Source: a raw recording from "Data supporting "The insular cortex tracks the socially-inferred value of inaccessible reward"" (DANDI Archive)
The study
Male mice learned that a cue predicts a chocolate milkshake. On separate days the cue came with the reward out of reach while three, one or no other mice could get it. Each session was followed by innocuous and painful stimuli. The authors ask how the insula represents a reward only others can reach, and whether exclusion changes responses to physical pain.

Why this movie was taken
It is one of many recordings and was not chosen for what it shows, so it may be uneventful. Awake wild-type C57BL/6J male Cage19-M2 (intermediate rank), after exclusion with three mice having access. A head-mounted one-photon miniscope images anterior insular cortex through a GRIN lens; GCaMP7f brightens when neurons are active. Left: fluorescence. Right: dF/F of the same field against each pixel's 25th percentile in the clip, -5.6% (black) to +64.3% (white). The clip covers 0 to 59.7 s in 200 frames (about 0.3 s each, 3 raw frames averaged), from 17.9 min into a 21 min recording. Hot water is logged at 14.9 s (may be approximate). Scale not recorded. The stored movie is motion-corrected, 8-bit and apparently spatially filtered: dF/F is relative, dark halos may be artefacts, bleaching is uncorrected, and orientation may be rotated or mirrored.

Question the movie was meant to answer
Does activity in the field change around the hot-water stimulus, and if so, where and when?

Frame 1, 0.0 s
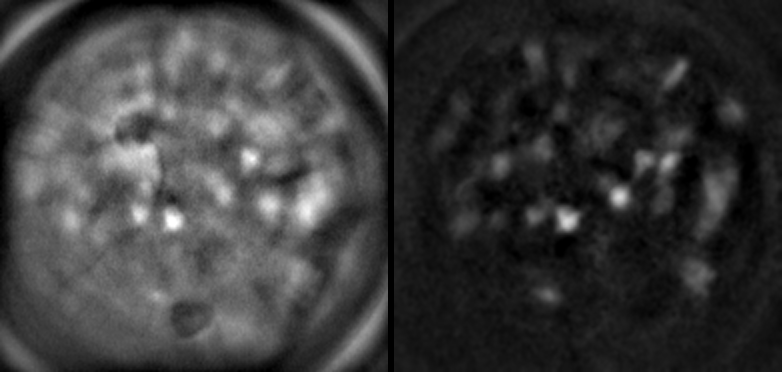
The insula as a whole handles taste, visceral, painful and thermal signals, but not evenly. In mice, skin warmth and cooling are mapped mainly in its posterior part (PMC9946826), while anterior insula takes comparatively strong input from prefrontal and motor cortex and sends about a third of its output to the striatum (PMC7538160). Its neurons are therefore placed to weigh a bodily event against motivation and action, and a heat response here could be sparse or indirect. When one of these neurons fires, calcium enters through voltage-gated channels and binds GCaMP7f. Fluorescence climbs within a fraction of a second. It half-decays within a few hundred milliseconds after brief responses elsewhere (PMC10060165), and more slowly after long bursts, so each bright spot reports recent spiking rather than single spikes. Compact spots are probably somata; broader, hazier patches may be out-of-focus cells or neuropil, which one-photon imaging cannot separate cleanly. Dark lines and patches in the fluorescence view probably mark blood vessels absorbing light.

About 15 s before the logged hot water, the network is already active, but sparsely. Two compact cells near the middle of the field stand well above their own baselines, a neighbouring pair is moderately raised, and an elongated patch toward one edge glows diffusely, while most of the field stays near baseline. Some cells bright in raw fluorescence show little dF/F, so resting brightness is not activity. Such spontaneous firing is expected in an awake mouse, and any heat response must exceed it. Noxious heat might recruit a distinct subset, a broad population, or suppress cells now active.

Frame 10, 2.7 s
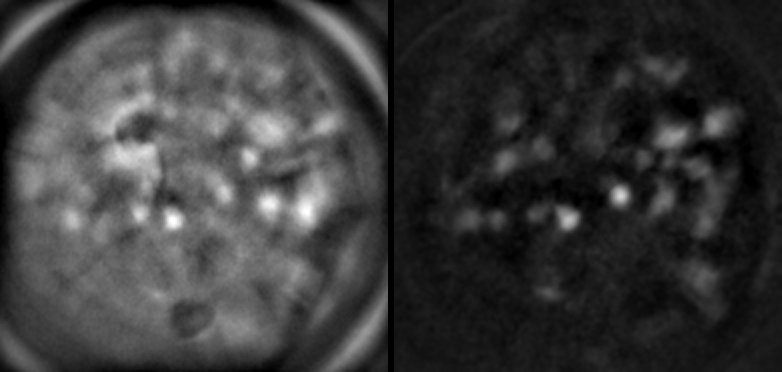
Active neurons in this part of the insula are changing over one after another, about 12 s before the logged water. Within the first second or so, a broad patch beside the moderately active pair brightens and then stays raised, while the pair itself fades as calcium is presumably cleared. A second patch, nearer the field's edge, climbs mainly from about 1.8 to 2.7 s. The elongated glow dims as smaller spots appear near its upper end and inward of it. These staggered rises suggest local groups recruited at different times rather than one synchronous volley, though slight tissue movement or filter halos could contribute where neighbours appear to trade brightness.

The two compact cells stay bright throughout. GCaMP7f would normally fade appreciably over this interval, so they are probably still spiking. What drives the turnover is unknown: movement, arousal, handling or lingering effects of earlier stimuli are all possible. A heat response will have to stand out from this shifting background.

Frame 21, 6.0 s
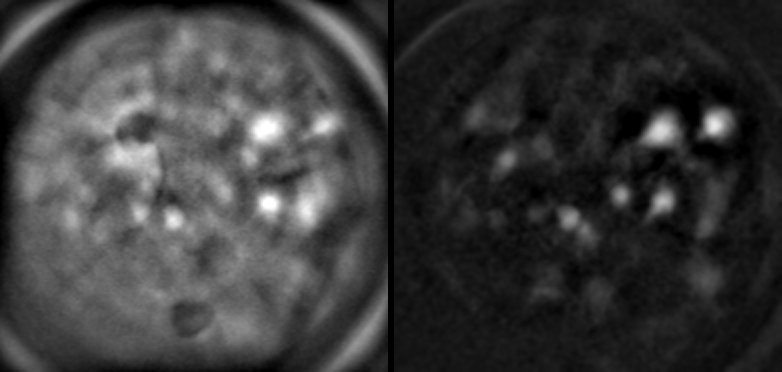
Activity is concentrating in a few strongly active cells in one part of the insular field, still about 9 s before the logged water. The two broad patches near the edge keep brightening on different schedules: the outer one peaks around 4.8 s and then slips slightly, while the inner one is still climbing at 6.0 s. A third cell, lying between them and the compact cells, rises until about 4.8 s and shows a tapered extension, perhaps a proximal dendrite. GCaMP7f itself rises much faster than these ramps, so the cells probably fire repeatedly, accumulating calcium over seconds.

Meanwhile, the two compact cells fade gradually, more slowly than calcium clearance alone would predict, suggesting reduced firing rather than an abrupt stop. A neighbour beside one of them switches on at about 3.3 to 3.6 s, brightens again to a peak near 5.1 s and is already slipping by 6.0 s, as two short bursts would do, so nearby cells are not all following the same time course. The darkening around the brightest cells is probably a filter halo and should not be read as inhibition. Ramps this large without logged heat raise the bar for calling a later rise heat-evoked.

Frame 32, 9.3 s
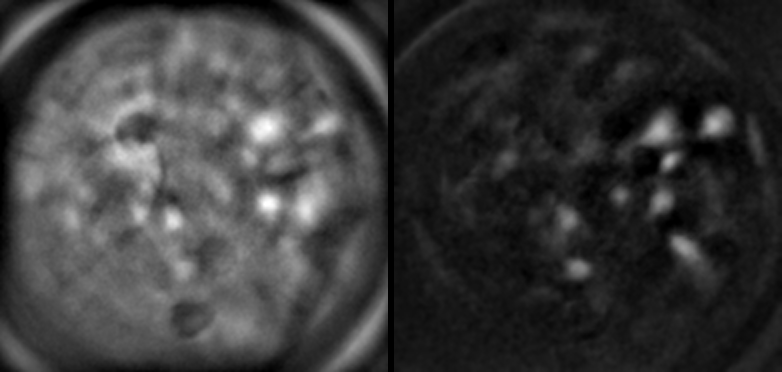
Activity in this part of the insula is passing from the strongly active cells to others beside them, still about 6 s before the logged water. The inner of the two large active patches peaks near 6.6 s, then declines with its outer partner and the tapered cell. All three stay clearly raised, so their firing has probably slackened rather than stopped. The older compact cells and those on the far side also dim.

Three signals join at different times. A small slanted cell between the inner patch and the tapered cell lights up from about 7.5 s and peaks near 8.4 to 8.7 s, with a matching raw rise. It has the place and shape of one member of the pair that was active at 0 s and had faded to baseline, so this is a neuron firing again rather than a new recruit, and its old partner does not return with it. An elongated signal emerges from about 7 s and strengthens to 9.3 s; it could be a soma with a process, though thin streaks at the lens rim suggest slight movement that may contribute. Another compact cell brightens sharply between 8.7 and 9.3 s, also in raw fluorescence, fitting a fresh burst of spikes. The staggered onsets again point to spontaneous or unlogged drive rather than a shared input.

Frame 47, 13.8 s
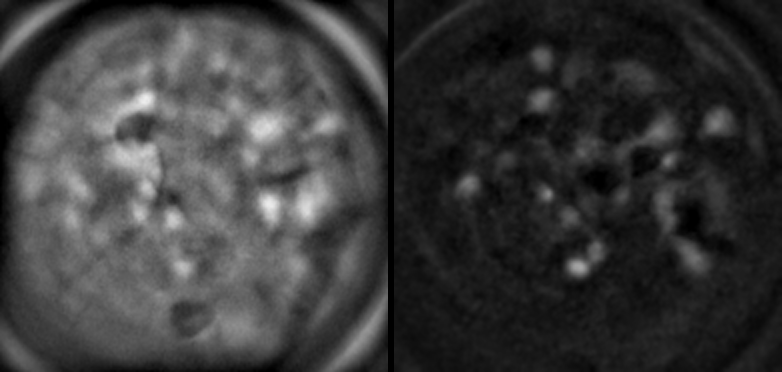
Activity is being shared among more, weaker cells of the insular field, about 1 s before the logged water. Between 9.3 and 10.2 s, at least three cells brighten in its middle and far side, more nearly together than the earlier recruits, while a diffuse patch emerges nearby. This clustering could reflect a brief shared input, perhaps from movement, arousal or handling, but it is too early to call heat-evoked unless the log is several seconds late.

The new recruits then diverge. The broad mid-field cell peaks near 10.5 s and loses about a third of its signal by 13.8 s, and a small compact cell peaks near 11.4 s before fading. The diffuse patch sharpens into a compact signal by 12.3 s and persists. Two more cells join late, one beside a compact cell already active at 9.3 s. Meanwhile the older large patches keep weakening, consistent with reduced firing, and the strongly active share of the field (above 15% dF/F) starts to shrink, from about 5.6% at 12 s to 4.5% at 13.5 s. A decline therefore begins before the water. The tapered cell's signal lengthens from 11.4 s beside a deepening dark area. The added part rises to a peak near 12 to 12.5 s while the tapered soma itself declines, which favours a separate cell or process joining over a simple shift of the tissue.

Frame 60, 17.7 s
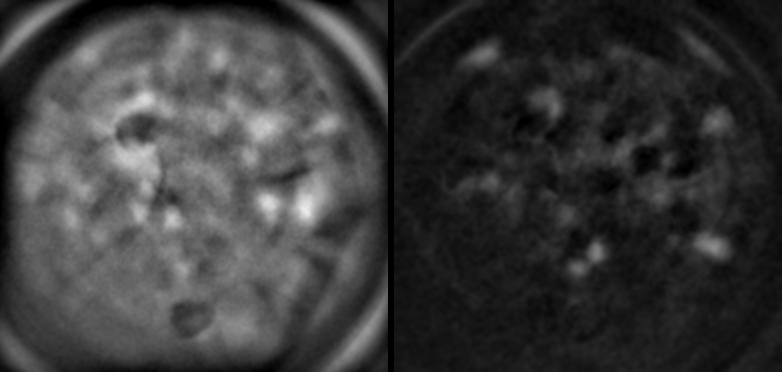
No field-wide volley follows the logged hot water; the insula falls quieter, continuing a decline that was already under way. The strongly active share of the field (above 15% dF/F) is about 2.5% by 16.5 s, roughly half of its value at 12 s. Two cells or cell groups on the far side brighten by 14.4 to 15.0 s, then fade by 16.5 s. Their rise starts before the log, so it fits ongoing activity unless the log is slightly late.

Two rises do start close to the log, both at about 15.3 s. Beside a cell already active at the dark, probably vascular spot, a neighbour with a tapered end climbs from 5 to 30% dF/F by 16.2 to 16.5 s and then weakens; its raw rise supports a burst of spikes. An elongated patch near the edge builds more slowly, to about 21% by 17.7 s. In the close pair, one cell fades while its partner brightens around 16.2 s, and another signal climbs fast from about 17.1 to 17.7 s near the old elongated one.

The two prompt rises are the best candidates for a sparse heat response through sensory or arousal pathways. Onsets were frequent before the water too, so their timing could be chance. The lens-rim streak strengthens slightly, but the stored images show no abrupt displacement at the log, so a large tissue shift is unlikely.

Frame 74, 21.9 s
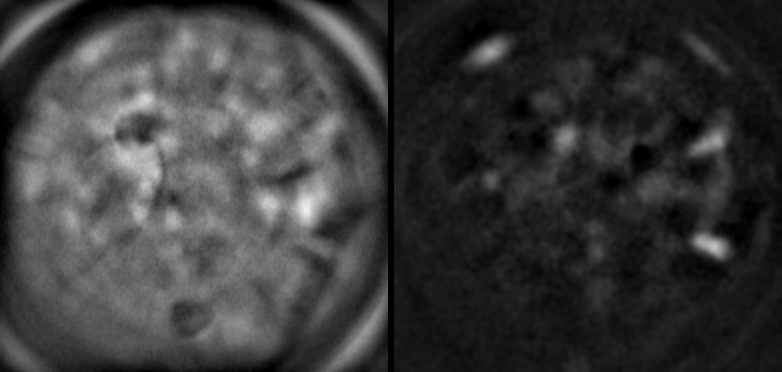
About 3 to 7 s after the logged hot water, the insula is at its quietest, with local, staggered activity rather than a shared heat response. The strongly active share of the field stays near 2 to 3%, about half of what it was at 12 s. A broad mid-field patch rises by 18.0 s and subsides over about 2 s, perhaps defocused cells or neuropil. The close pair fades as another diffuse patch appears beside it at 19.2 s, then weakens. A compact cell across the field peaks around 19.2 to 19.8 s, and another, after a small bump near 20 s, brightens sharply from 21.3 to 21.9 s, fitting separate bursts of spikes.

The strongest rises are near the field's edge. The elongated patch keeps climbing from 19.2 s, suggesting sustained firing if it is neuronal. On the opposite side, a slanted signal emerges at 20.4 s and peaks near 21.3 s, while another dips and rebounds. A faint curved band lies between these two, beside dark, probably vascular structures, so tissue shift or changing blood volume could contribute. Heat might be prolonging the lull, but the decline began before the log, so a delayed heat effect is not distinguishable from ongoing turnover.

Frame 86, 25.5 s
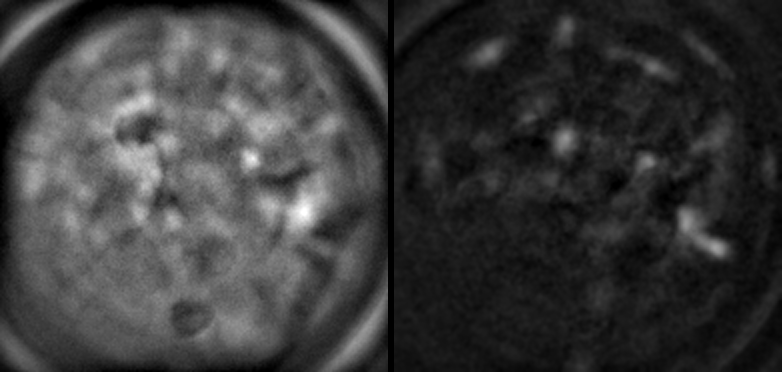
The insula hands activity to another few cells about 7 to 11 s after the logged water, with the field as a whole still quiet. The signal that had dipped and rebounded near the edge climbs further, from about 33 to 52% dF/F by 22.5 s, making it the strongest of the interval, then declines. The compact mid-field cell recruited at 21.9 s peaks by about 22.5 to 23.1 s, then also falls but remains raised, so it probably keeps firing at a lower rate. The elongated edge patch and, across the field, the slanted signal fade.

The clearest new event is a near-simultaneous start in separate cells at about 24.0 to 24.6 s. One is a mid-field cell, a member of the pair active at 0 s, that had sunk below its clip baseline by about 9 s, well before the water. Another is the brightest raw cell, and a third lies at the far edge. The first two climb steeply through 25.5 s with large raw rises, so they are almost certainly spiking. Starting within a few frames of each other, these scattered cells may share a brief input such as arousal or movement. The mid-field cell's long silence began too early to be caused by heat, and nine seconds is late for a direct response.

A streak-like signal also strengthens near the edge from about 22.5 s and persists; lens-rim bands appear nearby, so tissue movement may contribute there.

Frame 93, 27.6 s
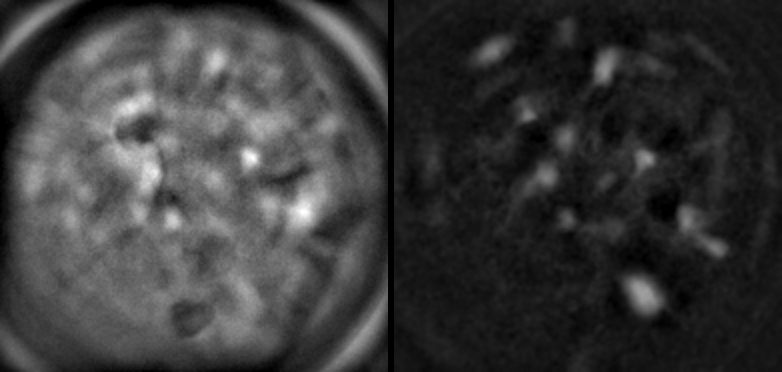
The insula becomes busier again, recruiting several separate cells within about a second, roughly 11 to 12 s after the logged water. A large cell or cell group in the previously quiet part of the field begins rising near 25.8 to 26.1 s and climbs steadily to about 27.3 s, as expected from repeated firing. A compact cell starts at about 26.1 s, peaks near 27.0 s and slips; it is one of the two compact cells that were strongly active at 0 s. Another near the edge rises between 26.4 and 27.6 s, and a tapered signal strengthens from 27.0 s. By the end, the strongly active share of the field is about 4.5%, recovering from its post-water low.

These recruits are scattered, and several also brighten in raw fluorescence, so tissue shift alone is an unlikely cause. A brief shared input such as arousal or movement is possible; a similar cluster before the water, and this long delay, weaken a direct heat explanation.

The mid-field cell that resumed near 24 s stays raised, while the older mid-field cell and the pair beside the brightest raw cell fade.

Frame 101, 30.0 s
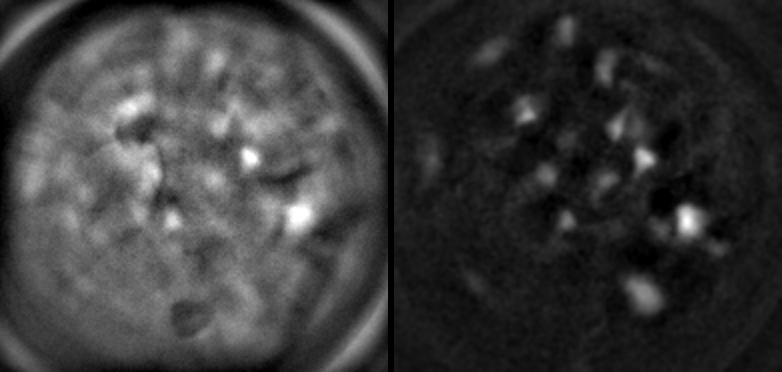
Insular activity shifts to another set of cells about 13 to 15 s after the logged water, again in a staggered order. A compact mid-field cell, already active, brightens mainly between 27.9 and 28.5 s and stays high. A thin process joins its angular body, probably a proximal dendrite, although an overlapping neurite is possible. A cell across the field strengthens at about the same time.

The strongest surge follows at the brightest raw cell, where one member of the fading pair rebounds from 28.8 s and climbs steeply to 29.7 s while its outer partner dims. The raw fluorescence rises and becomes more compact too, supporting renewed spiking, though tissue shift may contribute. A tapered cell near the mid-field cell emerges from 28.8 s and is joined by a fainter neighbour, and an edge cell brightens by 29.7 s.

The large cell recruited near 27 s declines slowly, and several older signals fade. These separate onsets suggest continuing local turnover, with no clear heat-locked response.

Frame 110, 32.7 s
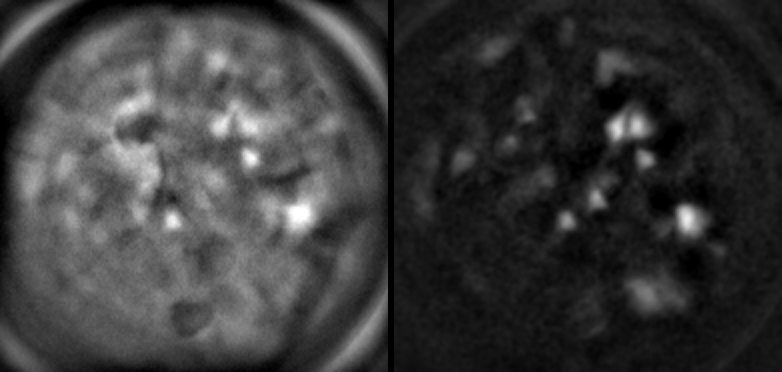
The insula builds activity in an adjoining pair of cells while others nearby wind down, about 15 to 18 s after the logged water. The tapered cell brightens first, mainly from 30.6 to 31.8 s, and its fainter neighbour nearly catches up by 32.7 s. Raw fluorescence rises in both, so renewed spiking is likely. Their lag could reflect shared local input with different firing rates, or simply independent bursts. The adjacent mid-field cell fades, while the brightest raw cell stays strongly active and only slips late.

Other recruits are staggered. A compact cell appears at 30.6 s beside a fading patch and sharpens by 32.4 s; another nearby strengthens around 30.6 s and holds, with a thin, possibly dendritic process showing intermittently. Two weaker signals emerge on the far side by 32.4 s. The large cell recruited near 27 s weakens as its signal broadens sideways, perhaps because an adjacent cell joins. This remains local turnover, not a clear heat response.

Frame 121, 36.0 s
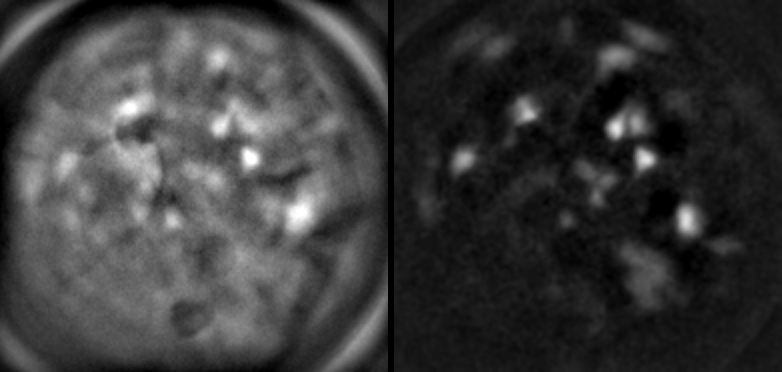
The insula's adjoining pair stops rising together and cells on both sides of the field join, about 18 to 21 s after the logged water. The fainter neighbour peaks near 33.0 to 33.3 s, just when the tapered cell dips, and fades from about 33.6 s; the tapered cell then climbs to its highest level near 34.2 to 34.8 s before slipping. Their separate courses favour differing firing over a purely shared drive. A thin process, probably a dendrite, points from the tapered cell toward mid-field.

There, two small signals join a fading compact cell by 34.2 s, forming a Y. They could be neighbouring somata or branching dendrites; one-photon blur cannot separate these.

Beside the dark, probably vascular spot, a cell climbs from 34.2 s onward. A far-side cell rebounds and the compact cell beside the pair surges, both from about 35.1 to 36.0 s. Raw fluorescence rises in all three, supporting renewed spiking. The near-coincidence of the last two might reflect brief shared input, but similar clusters occurred before the water. Late edge signals remain vulnerable to tissue shift.

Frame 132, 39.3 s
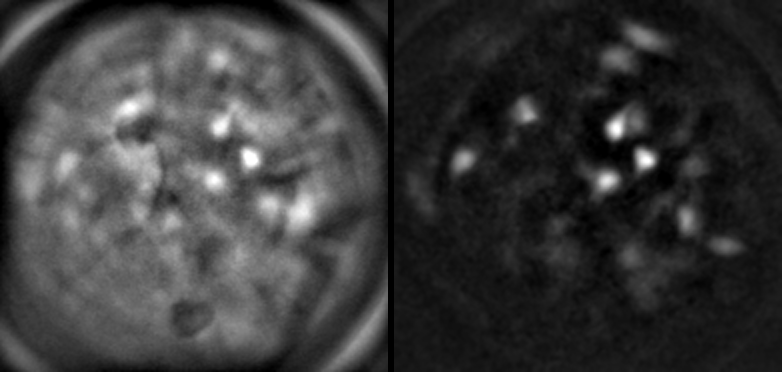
The insula concentrates activity in a few neighbouring mid-field cells about 21 to 24 s after the logged water. The compact cell beside the adjoining pair climbs until about 37.2 to 37.8 s and stays high, so it probably keeps firing. Within the Y-shaped group, one arm brightens from 37.2 s and becomes a distinct spot in raw fluorescence too. That supports a single active soma there; the weaker arms could still be its dendrites or other cells. The adjoining pair separates again: its brighter member dips near 37.5 to 38.1 s, then rebounds strongly by 39.3 s while its partner fades.

The brightest raw cell steadily declines, and a spot beside it regains raw fluorescence from about 38.1 s as its dF/F deficit disappears. It rises more steeply than its neighbour falls, so that cell is probably resuming activity, although a shrinking filter halo could contribute. The large cell group fades unevenly, and two edge signals strengthen, with tissue shift possible. These late, opposing changes still suggest local turnover rather than a heat-locked response.

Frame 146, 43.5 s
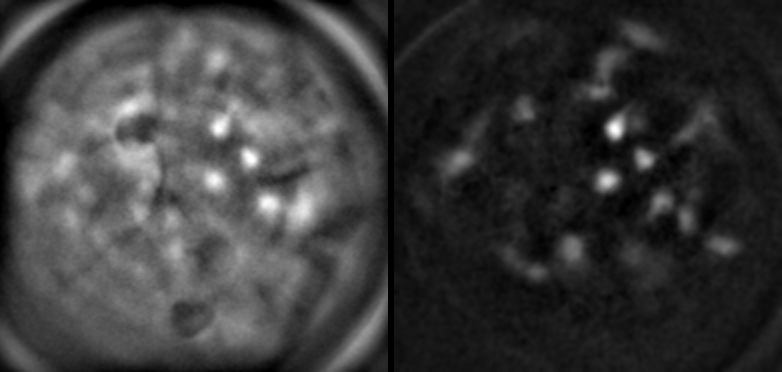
Insular activity persists in two neighbouring mid-field cells while others fade or join, about 24 to 29 s after the logged water. The tapered cell stays strongest as its partner fades further, and the compact cell beside them declines steadily. The Y-shaped group loses its arms by about 41.4 s, but its soma stays bright. The arms could be separate cells falling quiet, or thin dendrites clearing calcium faster than the soma.

Beside the brightest raw cell, the spot that had been regaining fluorescence, already above baseline at 39.3 s, climbs on to about 41.7 s and holds, with a thin process, probably a dendrite. Its clear raw rise now favours renewed spiking over a shrinking halo. Farther across, a diffuse patch peaks near 40.5 s, weakens, then sharpens by 43.5 s, while an elongated signal forms beside it.

Edge signals lengthen and reshape from 42 s as the rim streak reappears, so tissue shift may contribute. This remains staggered turnover.

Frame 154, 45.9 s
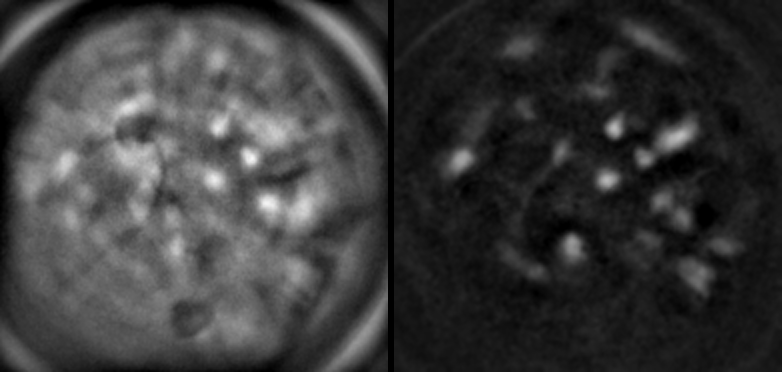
The insula recruits a new set of cells while its strongest mid-field cell winds down, about 29 to 31 s after the logged water. The cell that had sharpened by 43.5 s strengthens first, mainly from 43.8 to 44.7 s, then holds, so it probably keeps spiking. A faint elongated signal farther out becomes a strong, compact patch, climbing mostly between 44.7 and 45.9 s. Raw fluorescence rises there too, favouring a burst in one elongated cell or several overlapping ones.

Two patches near opposite edges emerge over 44.4 to 45.0 s and keep rising, and a far-side cell surges by 45.9 s. These overlapping onsets could reflect brief arousal or movement, but similar clusters preceded the water, so they do not establish a heat response. Meanwhile the tapered cell fades steadily, and its neighbouring soma slips only slightly.

A small signal with a thin curved tail appears by 45.6 s. It could be a neuron with a neurite, but it follows a dark, probably vascular line, so tissue shift or vessel change is also plausible.

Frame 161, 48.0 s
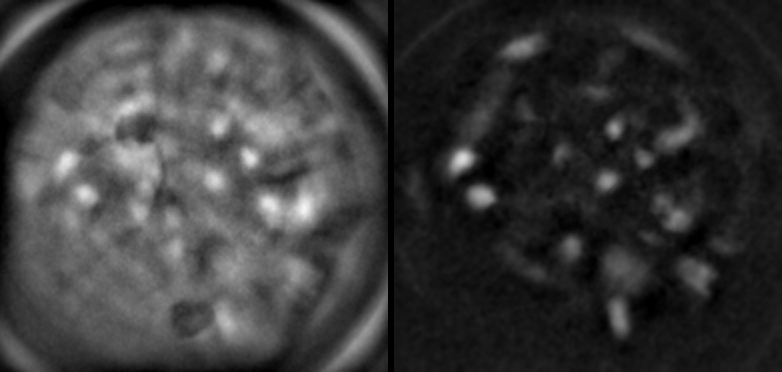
The insula recruits another group within about a second, roughly 32 to 33 s after the logged water, while several earlier signals fade. Beside the active far-side cell, a compact neighbour is silent at 46.5 s, starts at 46.8 s and is strongly active by 48.0 s. Its matching raw rise fits a fresh burst of spikes. The far-side cell, rising since before this interval, peaks near 47.4 to 47.7 s and slips as the neighbour still climbs, so the two are not simply driven together.

Across the field, an elongated signal beside a dark, probably vascular spot also starts at about 46.5 to 46.8 s and climbs through 48.0 s, likewise in raw fluorescence. A broad haze spreads next to it from 47.4 s, probably from deeper cells or neuropil. A mottled signal between the two brightest raw cells rises slightly earlier, reaching a peak near 47.1 s. The near-coincident starts could reflect brief arousal or movement, but the long delay gives no support for a direct heat response.

The elongated patch recruited by 45.9 s dims into a hook, suggesting unequal decline among overlapping cells or processes. The curved tail fades slightly ahead of its small signal, leaving both neurite and vessel-related explanations open.

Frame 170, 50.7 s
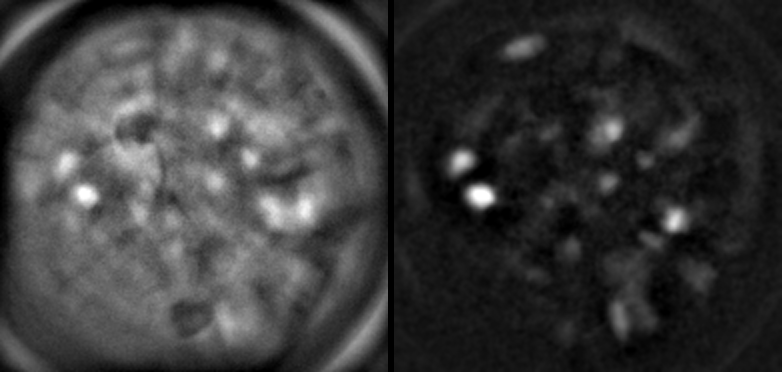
The insula narrows its strongest activity to a few compact cells while weaker signals subside, about 33 to 36 s after the logged water. In the far-side pair, the cell that was weaker at 48.0 s climbs mainly until 48.9 s, then stays high while its partner dims slightly to 49.2 s, holds, and turns up again at 50.7 s. Raw fluorescence agrees, so the first cell probably keeps spiking. Their different courses weaken the case for shared local drive, though inputs of different strength remain possible.

Between the two brightest raw cells, a mottled signal sharpens into one strong spot from about 48.3 to 49.2 s as its companion fades, and raw fluorescence fills in there too, favouring renewed firing; it steps up again at 50.7 s. A mid-field cell brightens and gains a broader shoulder from about 49 s, probably an overlapping neighbour.

The hooked patch and central soma decline. Beside the dark, probably vascular spot, the haze also fades as a faint adjacent signal emerges by 50.4 s; tissue shift could contribute. This remains local turnover without a clear heat response.

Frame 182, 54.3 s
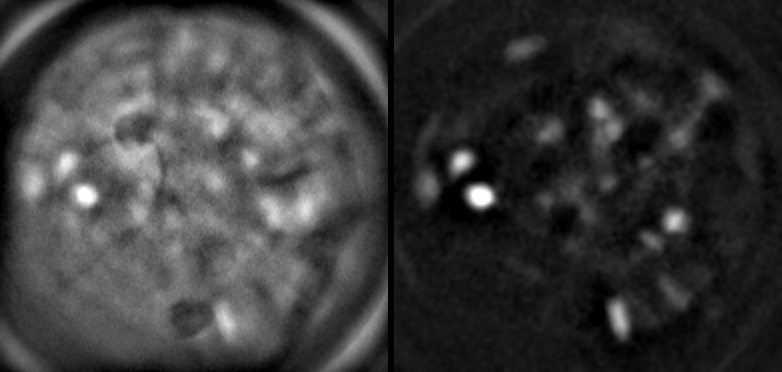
Insular cells in several places surge together at the start of this interval, about 36 s after the logged water. Within about a second of 50.7 s, the dimmer member of the far-side pair jumps from 48 to 62% dF/F with a sharp raw rise, and a small signal next to the strong spot between the brightest raw cells brightens. That spot climbs on to about 51.9 s, and two other patches begin rising. The other pair member reaches the top of the dF/F range, so its true peak cannot be read. Such tight timing in separate cells suggests a brief shared input, perhaps arousal or movement, but it comes far too late to be a direct heat response.

The cells then diverge. The dimmer pair member stays high until about 52.5 s and declines, as does the spot. A third cell beside the pair appears at about 52.2 s and climbs until 53.7 to 54.0 s with a matching raw rise. Beside the dark, probably vascular spot, the elongated signal brightens mainly between 52.5 and 53.4 s as its hazy companion fades, with raw fluorescence favouring one strongly firing cell. An adjacent patch peaks near 52.5 s and then weakens. The mid-field cell fades while its shoulder resolves into a separate spot by 53.1 s, supporting the overlapping-neighbour reading. A late edge signal beside a deepening dark area is less certain.

